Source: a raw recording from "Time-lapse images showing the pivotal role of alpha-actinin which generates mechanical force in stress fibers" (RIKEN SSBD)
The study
The authors compare mouse C2C12 myoblasts expressing an shRNA against all four isoforms of the actin crosslinker alpha-actinin (a knockdown, not a knockout) with cells expressing a non-targeting shRNA. The collection contains confocal time-lapse of stress fibers, FRAP of GFP-actin, and phase-contrast migration movies.

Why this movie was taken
It is one of several non-targeting control recordings on glass, made for comparison with knockdown cells; the migration set also uses 2.3 kPa polyacrylamide gel. Live cells were seeded sparsely on fibronectin-coated glass and grown overnight. Grey is phase contrast (Nikon BioStation IM, 37 C, 5% CO2), with no fluorescence, so no protein is reported. Single panel, 25 frames 10 min apart, 0 to 240 min; 0.441 µm per pixel, field 353 x 265 µm. No stimulus or drug is recorded. Seven focal planes 2 µm apart were taken; only the plane sharpest overall is shown, so parts of cells may be out of focus. Contrast is fixed, bright halos can clip, and neither drift nor background is corrected. Stationary blurred rings or shading, and whole-field brightness changes, are probably instrumental (inferred).

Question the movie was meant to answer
How do sparse control cells move and change shape on glass over 4 hours, for comparison with alpha-actinin knockdown cells?

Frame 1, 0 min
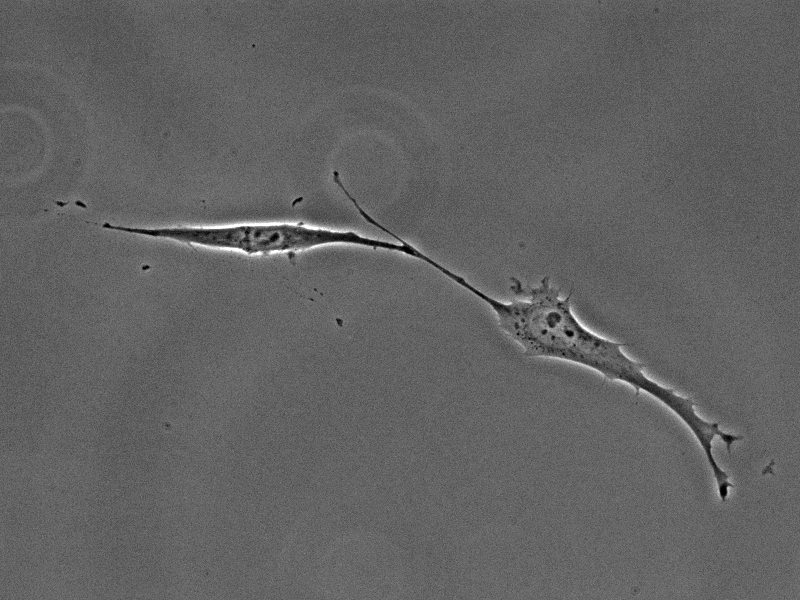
Two muscle precursors, C2C12 myoblasts with alpha-actinin left intact, are attached and stretched out on fibronectin-coated glass. When such cells crawl, actin polymerisation pushes the leading edge out and integrin adhesions grip the fibronectin. Myosin II pulls on actin bundles, which alpha-actinin crosslinks, to move the body and free the rear. The recording sets the normal balance of protrusion, tension and release against which knockdown cells can be judged; phase contrast shows only its outcome, not the fibers or adhesions.

Both cells are elongated. One is a narrow spindle roughly 135 µm long, its bright halo suggesting a thick, poorly spread body, and it has no broad lamella that would reveal a direction of travel. The other is flatter around its nucleus, with small lobes and spikes pushing out beside it, next to what looks like a separate fragment on the glass. Its smooth inward-curving margins between pointed corners fit a contractile cortex pulling between discrete adhesions, and its far arm ends in a fork.

A thin process from the flatter cell meets the spindle's tip and seems to continue beyond it to a small knobbed end. This is probably a retraction tail still anchored to the glass, though crossing processes or a link left from division are possible. One frame cannot tell whether either cell is moving.

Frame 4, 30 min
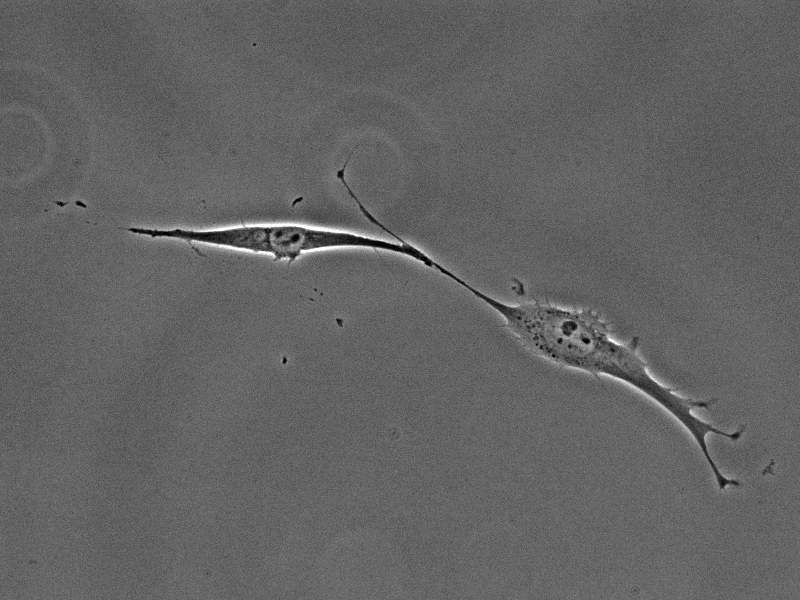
Both myoblasts are now crawling the same way, each nucleus shifting roughly 8–9 µm toward the flatter cell's forked arm while particles stuck to the glass stay put, which rules out drift. In the spindle, front advance and nuclear movement come before rear release: its leading tip creeps about 10 µm along the neighbour's thin process and the nucleus follows, while the trailing tip holds for about 20 min and then shortens by about 10 µm in the last 10. This fits adhesions resisting myosin tension until they let go, though neither adhesions nor tension is visible.

The flatter cell's nucleus moves toward arm tips that advance little, so its body is probably being pulled toward existing anchors. The lobes beside its nucleus withdraw, leaving fine spikes, probably filopodia or retraction fibers, while small ruffles appear farther forward on the same flank and a side branch emerges near the fork: protrusion is shifting toward the front arm rather than stopping. Its thin process stays anchored behind it, supporting the retraction-tail reading, although a fine thread now beyond the knob hints that this end is still active. The fragment beside the cell stays where it was as the cell moves, so it is not a protrusion.

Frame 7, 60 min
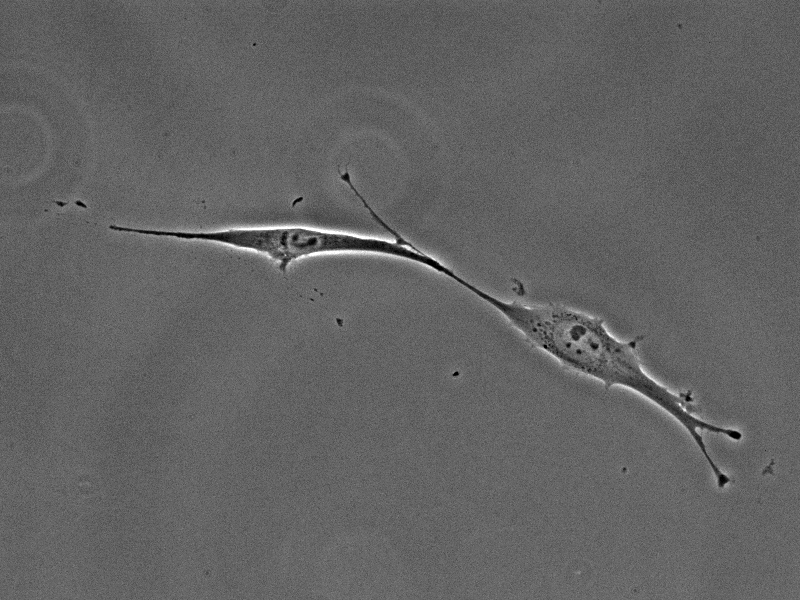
The spindle myoblast is now lengthening at both ends rather than simply crawling. Its leading tip advances about 8 µm along the neighbour's thin process and its nucleus follows by about 7 µm, while its rear tip steadily regrows by nearly 9 µm. The 30 min shortening was therefore a reversible pull-back, not a lasting release. The regrowth follows a faint line on the glass, so the tail is probably refilling a retraction fiber or re-protruding along old adhesive track. A faint spike below the front arm thickens into a knobbed side process at 40 min and is gone by 50, a failed probe.

The flatter cell slows, its nucleus gaining only about 4 µm, mostly early. Its two main arm tips stay put but condense from splayed ends into dark knobs, a third branch withdraws, and the fork's web recedes. Protrusion there has probably given way to contraction against held adhesions. Its thin process straightens as the knob shifts slightly toward the cell, which fits tension, though short threads persist at that end. As it straightens, a gap opens between the process and the spindle's front arm just behind the spindle's tip, bridged by a small web, which favours two cells in contact over one fused cell.

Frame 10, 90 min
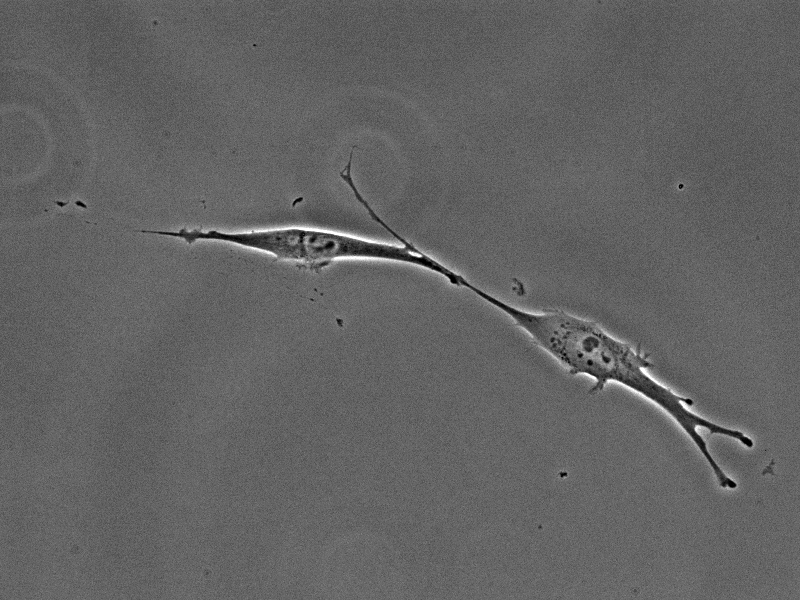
The spindle myoblast returns to net crawling as its rear lets go. The trailing tip, which had regrown, shortens by about 13 µm, fastest in the first 10 min, then stops as a fine thread. The nucleus moves forward about 8 µm, nearly all by 80 min, and the leading tip gains roughly 6 µm, mostly after rear shortening begins. Losing rear grip probably lets myosin tension draw the body forward; adhesions remain unseen.

The flatter cell speeds up, its nucleus gaining 7–8 µm, mostly after 70 min. Both arm tips extend first, by about 4–6 µm, one briefly fanning out before condensing into a knob. Protrusion there is therefore intermittent rather than finished, probably alternating with re-anchoring and pulling.

Its thin process stays separated from the spindle's front arm by the gap behind the tip, while small bridges across it change from frame to frame and the tip itself still lies against the process, as expected of contact rather than fusion. By 90 min, the far knob opens into a small web with a longer thread: this anchored tail can still protrude, so it is not merely a passive retraction remnant.

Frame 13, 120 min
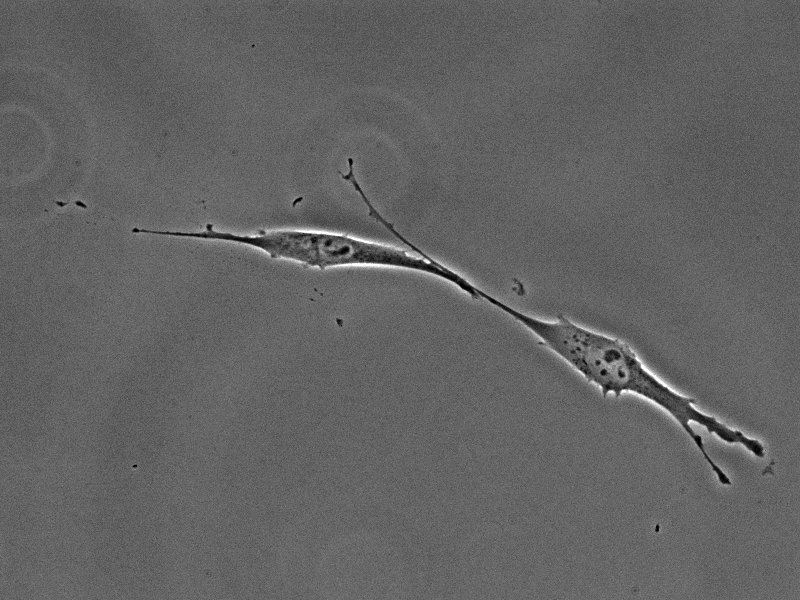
Both myoblasts advance while their rear ends stay held, so each lengthens. The spindle's nucleus moves about 7 µm, nearly all by 110 min, and its leading tip gains about 10 µm along the neighbour's process, with over half of that between 100 and 110 min. The body thus begins to move before the front's main burst. The rear tip stays put and condenses from a thread into a dark knob, probably a renewed anchor. Body advance therefore doesn't need rear release, which weakens my 90 min suggestion. The spindle keeps advancing despite contact, so the neighbour's process may guide it.

The flatter cell gains about 10 µm in two pulses. Its fork grows unequal: the upper arm extends about 5 µm by 100 min, sprouts brief spikes, then thickens, while the lower arm thins and its tip barely slips back. The cell is probably committing material and traction to one front. Its far rear web closes into two small prongs that hold their place, so protrusion there was short-lived, and its long process is drawn out as the body leaves.

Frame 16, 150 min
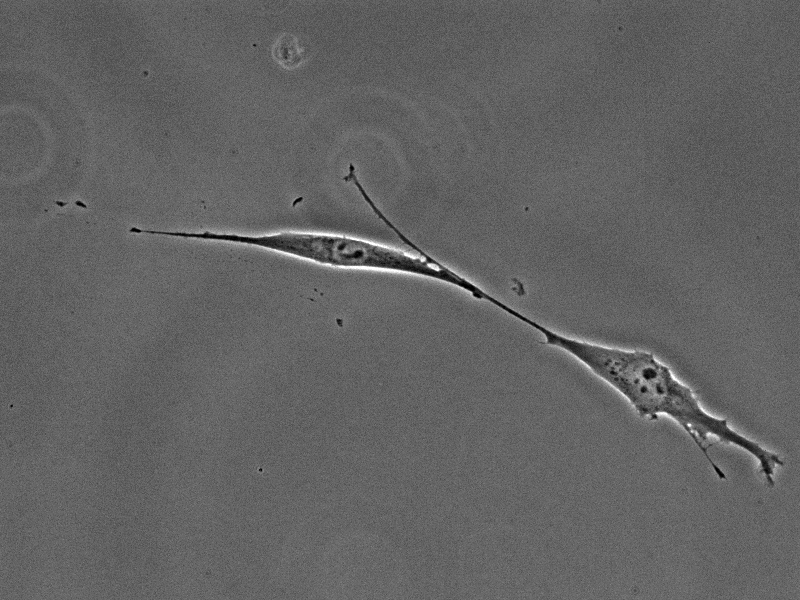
The flatter myoblast moves faster as it commits to one front. Its nucleus gains about 18 µm, mostly after 130 min, while the upper arm advances about 10 µm and opens into spiky prongs. The lower arm's tip slips back only about 3 µm. The advancing cell body overtakes the fork, partly closing it around small gaps and leaving the lower arm as a thin side tether. Protrusion and traction have probably shifted to the upper arm. The rear narrows around a spike that barely moves, probably a lingering adhesion, and the far tail also largely holds, so the process is drawn out and smoother.

The spindle's leading tip stalls and ends as a knob, although its nucleus moves about 7 µm, nearly all by 140 min. Its rear stays anchored while flank spikes withdraw. The body is therefore shifting between two nearly fixed ends, probably under cortical tension. Contact with the neighbour's process, which I suggested might guide the spindle, does not sustain tip advance.

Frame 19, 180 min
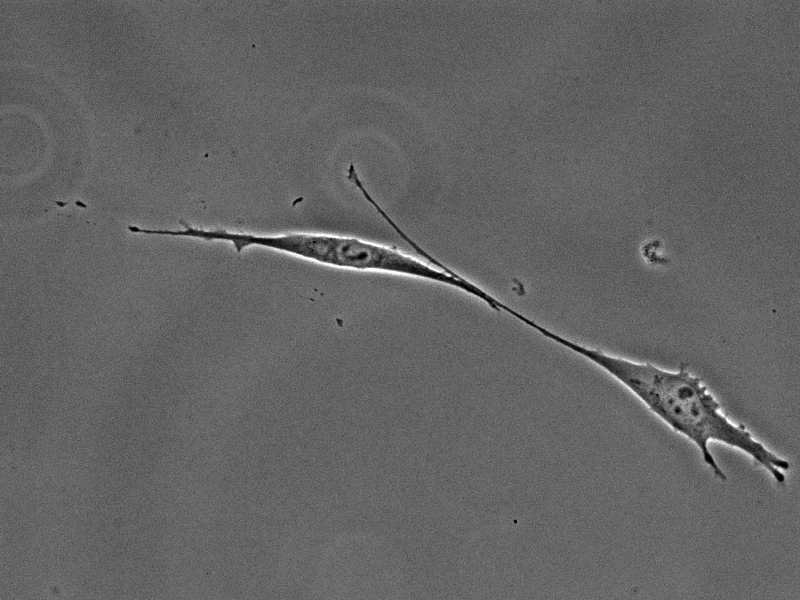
The flatter myoblast catches up with its front, and that front then stalls. Its nucleus advances about 18 µm but slows each step, from roughly 8 to 4–5 µm per 10 min. The upper arm gains only about 3–4 µm, nearly all by 160 min, then condenses from spiky prongs into two dark knobs. The body fills the fork's gaps by 160 min, leaving the lower arm short and thicker with its tip still held. Actomyosin contraction is probably hauling the body onto existing anchors, and the slowing fits that slack running out. The rear spike is essentially gone by 170 min, suggesting local release, while the far tail still holds. Small spikes and ruffles multiply along the flank beside the nucleus, possibly new probing.

The spindle reverses its pattern: its nucleus barely moves, yet its leading tip advances about 9 µm along the neighbour's process, mostly after 160 min. The earlier stall was therefore a pause, and guidance remains possible. Its anchored tail sprouts side spikes and a small triangular protrusion, so protrusive activity isn't confined to the front.

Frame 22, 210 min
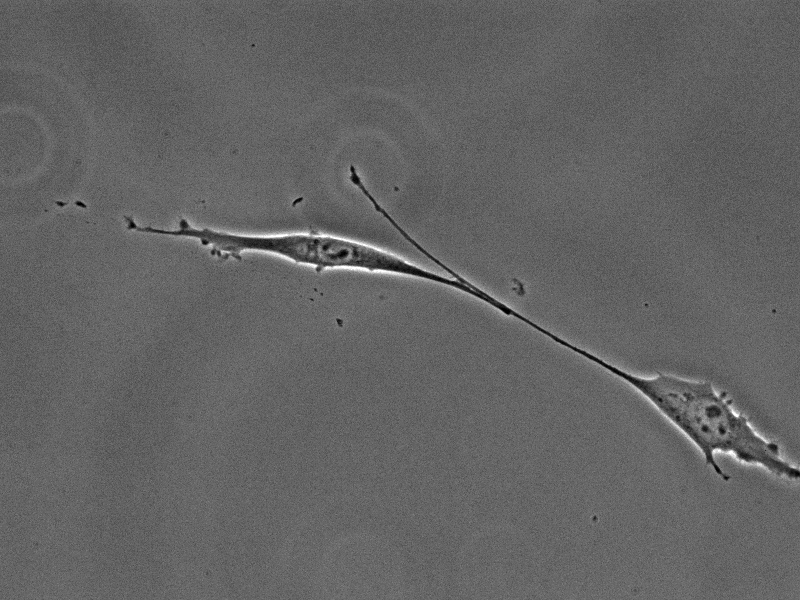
The spindle myoblast may be starting to reverse polarity. Its nucleus, which had advanced or paused until now, moves about 8–9 µm back toward the tail, mostly after 190 min. The tail thickens and its flanks sprout ruffles and knobs, while its tip holds and opens into small prongs by 210 min. Protrusive actin is probably now drawing traction and cytoplasm rearward. The original leading tip still gains about 5 µm, mostly in the last 10 min, so this is two-ended competition rather than a completed reversal.

The flatter myoblast's front stall was also only a pause. Its tip re-splays by 190 min and runs out of view by 210, while nuclear steps rise from about 3–4 to 6 µm per 10 min, about 14 µm in total. Beside the nucleus, a ruffle grows, condenses into a knobbed corner, then recedes: a lateral probe that fails to become a lasting front. The lower arm's tip and far tail still hold, so the advancing body further draws out its process.

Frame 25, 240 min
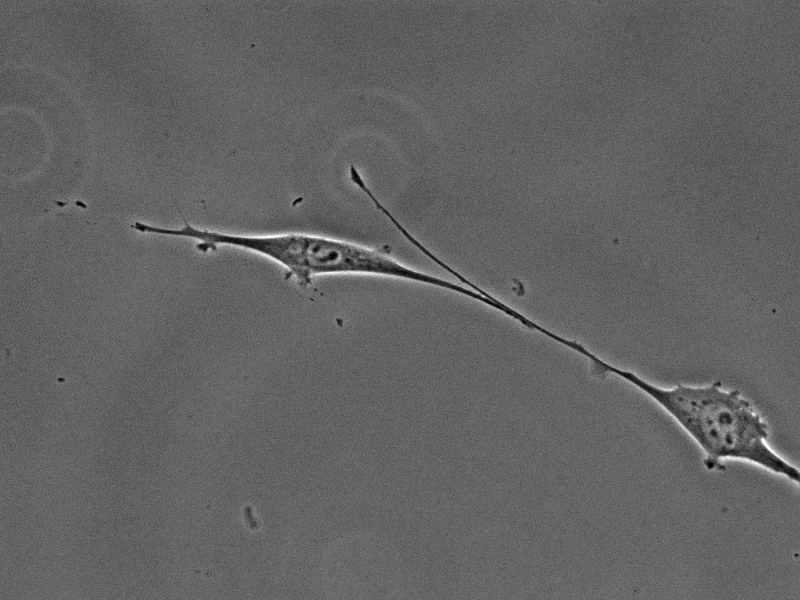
The flatter myoblast loses its side anchor and slows. Its lower arm, whose tip had held for hours, shortens about 7 µm by 220 min, then stops as a sharp corner that sprouts small knobs by 240. This fits adhesion failure under tension, then re-anchoring. The nucleus gains only about 5 µm, so that tether was probably not what limited advance. The front arm narrows while the flank beside the nucleus broadens and ruffles, suggesting protrusion is spreading sideways, although the front tip lies out of view. The far tail holds, and a thin web appears on the process in the last frame, probably local actin-driven protrusion, though one frame cannot show whether it lasts.

The spindle's reversal falters. Its nucleus slips back about 3–4 µm by 220 min, then nearly stops. A fan beside it flares and shrinks, the tail tip retracts about 3–4 µm, mostly after 230, and the original front advances about 12 µm along the neighbour's process, among its largest gains. The 210 min shift therefore looks more like repositioning between competing ends than repolarization.

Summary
C2C12 myoblasts crawl by coupling actin-driven protrusion and adhesion to actomyosin contraction and rear release. Here only the resulting shapes are visible. Both cells first crawled the same way, intermittently. The flatter cell held a forked front while its nucleus crept forward. From about 100 min it favoured the upper arm, and its nucleus then moved fastest, about 36 µm between 120 and 180 min. The lower arm's tip held until it shortened by 220 min, probably because an adhesion failed. The far tail stayed nearly fixed throughout, so the advancing body drew its process out from roughly 90 to 165 µm.

The spindle moved by partly independent front, nuclear and rear steps. Its tail shortened by 30 min, regrew by 60, shortened again by 90, then largely held. Its nucleus advanced about 40 µm by 180 min and slipped back about 13 µm by 240, while its front kept extending along the neighbour's process. Side probes came and went without producing a lasting new front.

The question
The movie answers partly. These two control cells stay elongated and move in pulses, with persistent anchors and short-lived lateral protrusions. The flatter nucleus travels about 85 µm in 4 h, roughly 21 µm/h, within the 6–60 µm/h quoted for mesenchymal cells (PMC5158045), and slows near the end. The spindle nucleus nets only about 27 µm, yet the cell lengthens from about 135 to 180 µm. Frames at 0, 120, 180 and 240 min show this best.

Two touching cells cannot define the control population, and contact may shape their movement. Other control recordings on glass show broader cells with lamellae or several arms, and four nuclei followed in two of them net roughly 15 to 110 µm in 4 h, so neither this narrow shape nor this speed is typical of all controls. The flatter cell's front is out of view by 210 min. Without a matched comparison with knockdown cells, nothing here shows what alpha-actinin contributes; adhesions, fibers and forces are also unseen.

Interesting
1. The spindle's front extends about 62 µm along the neighbour's process despite contact, in bursts and pauses. Contact guidance, deposited matrix or simple alignment could explain this; on aligned fibers, guidance acts at the level of single protrusions (PMC5662575), but here it rests on one pair. Compare isolated cells with cells meeting processes or fibronectin lines, and stain for deposited matrix and cadherins.

2. The flatter cell's far tail stays anchored yet opens a web at 90 min, the process sprouts a short side spike at 130–140 min, and a web appears along it in the last frame. Long tails may keep local protrusive machinery rather than acting as passive tethers. The shape changes are clear; the mechanism is a guess. Image actin, paxillin and Rac activity there, and cut the process by laser to test tension.

3. The spindle's nucleus moves back after 180 min while its front advances. Competing traction at the two ends may reposition the nucleus without full repolarization. The uncoupling is clear, its cause uncertain. Traction microscopy with nuclear and centrosome markers, plus local myosin inhibition or nesprin disruption, could separate cortical pulling from nucleus–cytoskeleton coupling.

